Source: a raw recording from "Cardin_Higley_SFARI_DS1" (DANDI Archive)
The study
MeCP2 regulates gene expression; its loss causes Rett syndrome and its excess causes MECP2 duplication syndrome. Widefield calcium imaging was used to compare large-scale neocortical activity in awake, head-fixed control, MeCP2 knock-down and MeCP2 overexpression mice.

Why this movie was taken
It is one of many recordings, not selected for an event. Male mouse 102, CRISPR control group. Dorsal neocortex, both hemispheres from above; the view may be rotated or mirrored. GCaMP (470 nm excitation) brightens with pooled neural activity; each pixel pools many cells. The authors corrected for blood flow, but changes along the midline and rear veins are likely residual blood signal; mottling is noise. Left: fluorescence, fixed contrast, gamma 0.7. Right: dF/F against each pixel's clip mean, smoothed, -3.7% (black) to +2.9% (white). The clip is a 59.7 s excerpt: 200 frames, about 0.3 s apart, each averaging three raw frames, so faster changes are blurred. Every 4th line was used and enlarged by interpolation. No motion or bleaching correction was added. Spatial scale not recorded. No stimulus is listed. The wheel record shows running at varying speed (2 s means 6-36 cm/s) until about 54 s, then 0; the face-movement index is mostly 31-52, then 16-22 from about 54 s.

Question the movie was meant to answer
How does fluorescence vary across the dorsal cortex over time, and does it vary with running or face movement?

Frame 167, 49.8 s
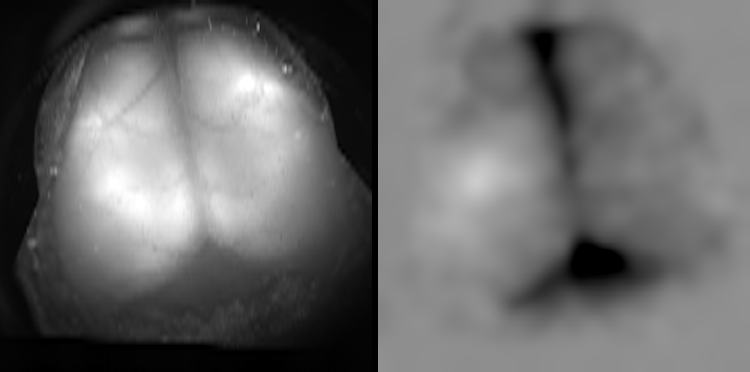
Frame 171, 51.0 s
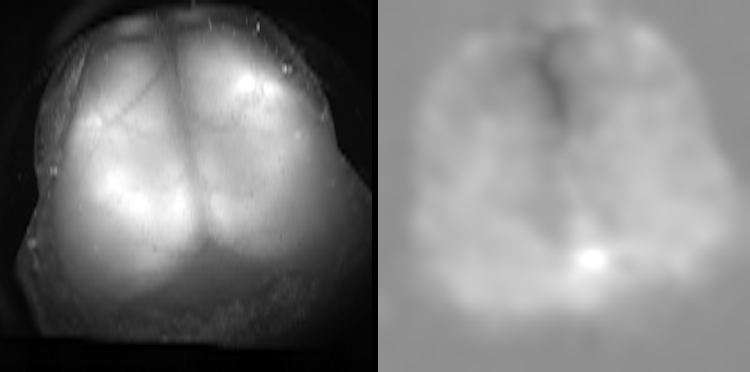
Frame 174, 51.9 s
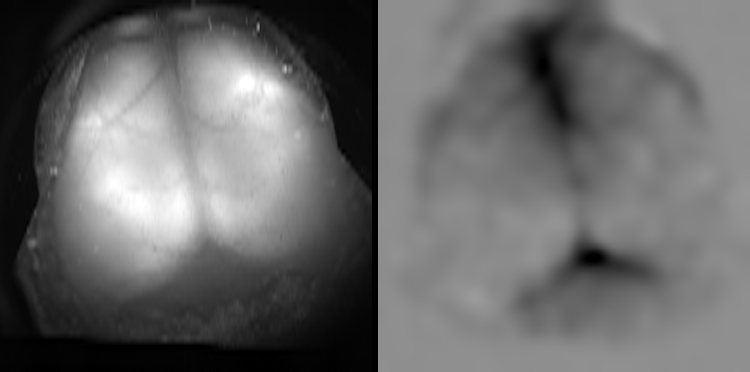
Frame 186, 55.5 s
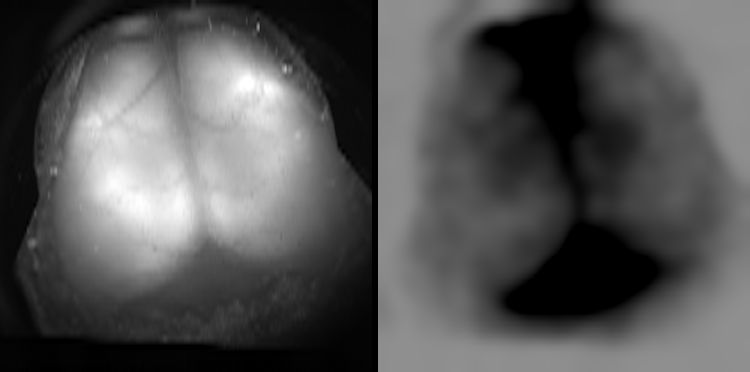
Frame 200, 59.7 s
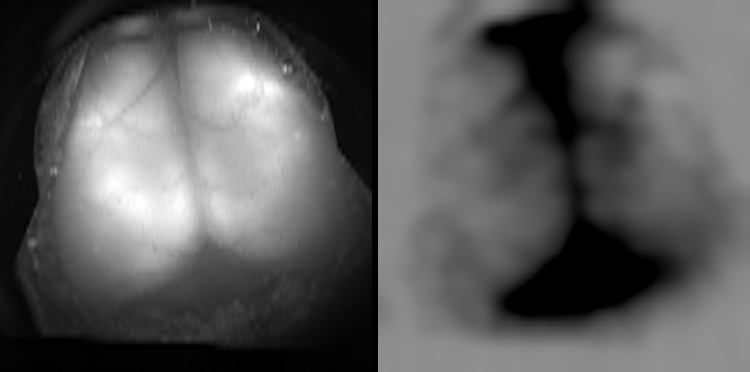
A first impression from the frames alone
Paired paramedian patches drop below their surroundings when the mouse stops, and stay down. Seen: around the stop near 54 s, two roughly mirror-placed patches become darker than adjacent cortex. They are clear at 55.5 and 56.1 s, faint near 57.9 s and visible again at 59.7 s. They ride on wider fluctuations, which a spreading shadow from the dark sinus would not easily give, because each patch is separated from the sinus by lighter cortex. Established: limb sensorimotor cortex receives movement and touch input during running. Inference: loss of locomotor input leaves a somatotopic deficit, larger than the general fall in arousal. The notes report the same pattern in other control recordings, so it may be a usable within-mouse landmark for testing MeCP2 effects. It is one stop here, and face movement fell at the same time.

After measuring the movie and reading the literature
Paired sensorimotor patches dim when running stops
When head-fixed mice stop running, a mirror pair of patches in the middle of the cortex, perhaps its limb area, dims more than the cortex to its sides; it happened at all nine stops examined in four mice, fits what is known of running, and is not yet cleanly separated from blood signals.

The tests that matter most could not be run: no violet or GFP channel, no limb map, no limb video. In the main clip, moreover, the statistics favour the sinus and face over the wheel. What follows is therefore seen as an event and inferred as a cause.

Seen: as mouse 102 stops at about 54 s, two mirror-placed patches sink below the cortex around them and stay low, with fluctuations. Their contrast goes from +0.07% running to -0.69% still, on both sides and in both panels. ROIs carried over from the other session agree, and the position leads mirror-pair scans. Some of the drop is higher gain to a cortex-wide fall, but a -0.57% residual remains. The first reader's argument that lighter cortex separates each patch from the sinus is weak here: the patches are shoulders on the dark midline, with a gap of 0.1% on the right and none on the left.

It repeats. Contrast fell at 9 of 9 stops and rose at 10 of 10 starts in 5 running movies from 4 of 4 mice, though one stop and one start were slight. With one knock-down and one overexpression mouse, nothing follows about MeCP2.

Cause: mouse 01 gives the best evidence. There the patches are focal and well clear of the midline, light up when running begins and darken when it ends, while the sinus hardly differs. Running is known to fill limb cortex with blood, which should dim it during running; the patches brighten, though over-correction could reverse that. High face movement without running leaves the patches low in mouse 102, but in mouse 12 they rise with face movement at almost no wheel travel, and still-period face correlations are positive in three of three movies tested. I therefore put loss of body-movement drive to sensorimotor cortex at about 70%, with blood about 15% and arousal about 12%. 'Limb' rests on approximate position.

This is expected biology. Limb somatosensory cortex best separates moving from resting in widefield calcium imaging (PMC10986998), and its spiking rises with locomotion (PMC6893036). One study found increases maintained during spontaneous stopping (PMC10120783), which fits less well. What is left as new is a descriptive stop-aligned map. A post-run dip below earlier rest, clear after one run in mouse 01, is inconsistent in mouse 12 and may be blood. The deciding test is many stops after long rest, with the violet channel, GFP-only mice, limb video and an evoked limb map.

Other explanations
1) Residual blood signal or over-correction, about 15% as main cause. For: sinus weights highest in 2 of 5 running movies, both mouse 102; shoulders on the midline band; pixels are raw counts and how far correction reached them is unclear; over-correction would give the right sign. Against: mouse 01's sinus dissociation, zero lag, no vessel outline.
2) Arousal/face movement rather than body movement, about 12%. For: main clip face r=0.86; mouse 12 contrast rises with face 47-55 at wheel 2, still-only r(face)=0.83 (19 bins); mouse 403 still-only 0.66 (10 bins), mouse 01 0.41 (23 bins). Against: 102 second session, face 82-84 at wheel 0-3 gives -0.79/-0.55; mouse 01 mostly low at face 62-71 without running.
3) Spread of the sinus shadow. For mouse 102 this is not excluded by the profiles, contrary to the first reader; mouse 01 argues against it as the general cause. About 3%.
4) Higher gain to a cortex-wide fall: contributes (slopes 1.13-1.41 in running) but leaves the residual above. Drift, bleaching, clipping: <2%, reversible in other clips.

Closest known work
NEAREST: PMC10986998 (opened): widefield cortical calcium imaging, rest versus voluntary locomotion; forelimb and hindlimb S1 of both hemispheres separate the states best. Same region and contrast, by decoder importance. Left as new here: only the stop-aligned map of a paired drop relative to neighbours, a descriptive detail.
PMC10120783 (opened): 405 nm-corrected GCaMP6f; S1 nodes show the largest activation in steady walk. Differs: activity falls after motorized stops, but in spontaneous stopping the increases are maintained and anterior M2 rises, which does not match a drop at spontaneous stops straightforwardly.
PMC6893036 (opened): locomotion raises spiking/gamma and blood volume/flow in FL/HL cortex; no calcium map.
PMC11931294 (opened): draining and meningeal veins lose haemoglobin at locomotion onset; likely basis of the sinus changes.
PMC10997332 (opened): eGFP shows haemodynamic fluorescence changes at locomotion onset, in both directions by preparation; a warning for the sign argument.
PMC7213975 (opened): MeCP2 loss in VIP cells alters locomotion modulation of firing; no widefield limb map in the passages read.

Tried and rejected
Projection, averaging and excerpting: 3-frame averaging and line skipping cannot make a paired step; the clip mean as baseline means 'dark' only says lower than a mostly running clip, not below rest; damping of dim and noisy pixels in the right panel could exaggerate centre over edge, but the undamped left panel agrees; 5 px smoothing can blur the sinus into the patches and so hide or reduce a light gap. Selection: transferred ROI and mirror scans. Pure gain of a cortex-wide signal: residual remains. Vessel outline. Graded speed code: r=0.26 within running in the main clip. First reader's light-gap argument: not upheld in the main clip. Not runnable: violet, GFP, limb map, fast wheel trace.

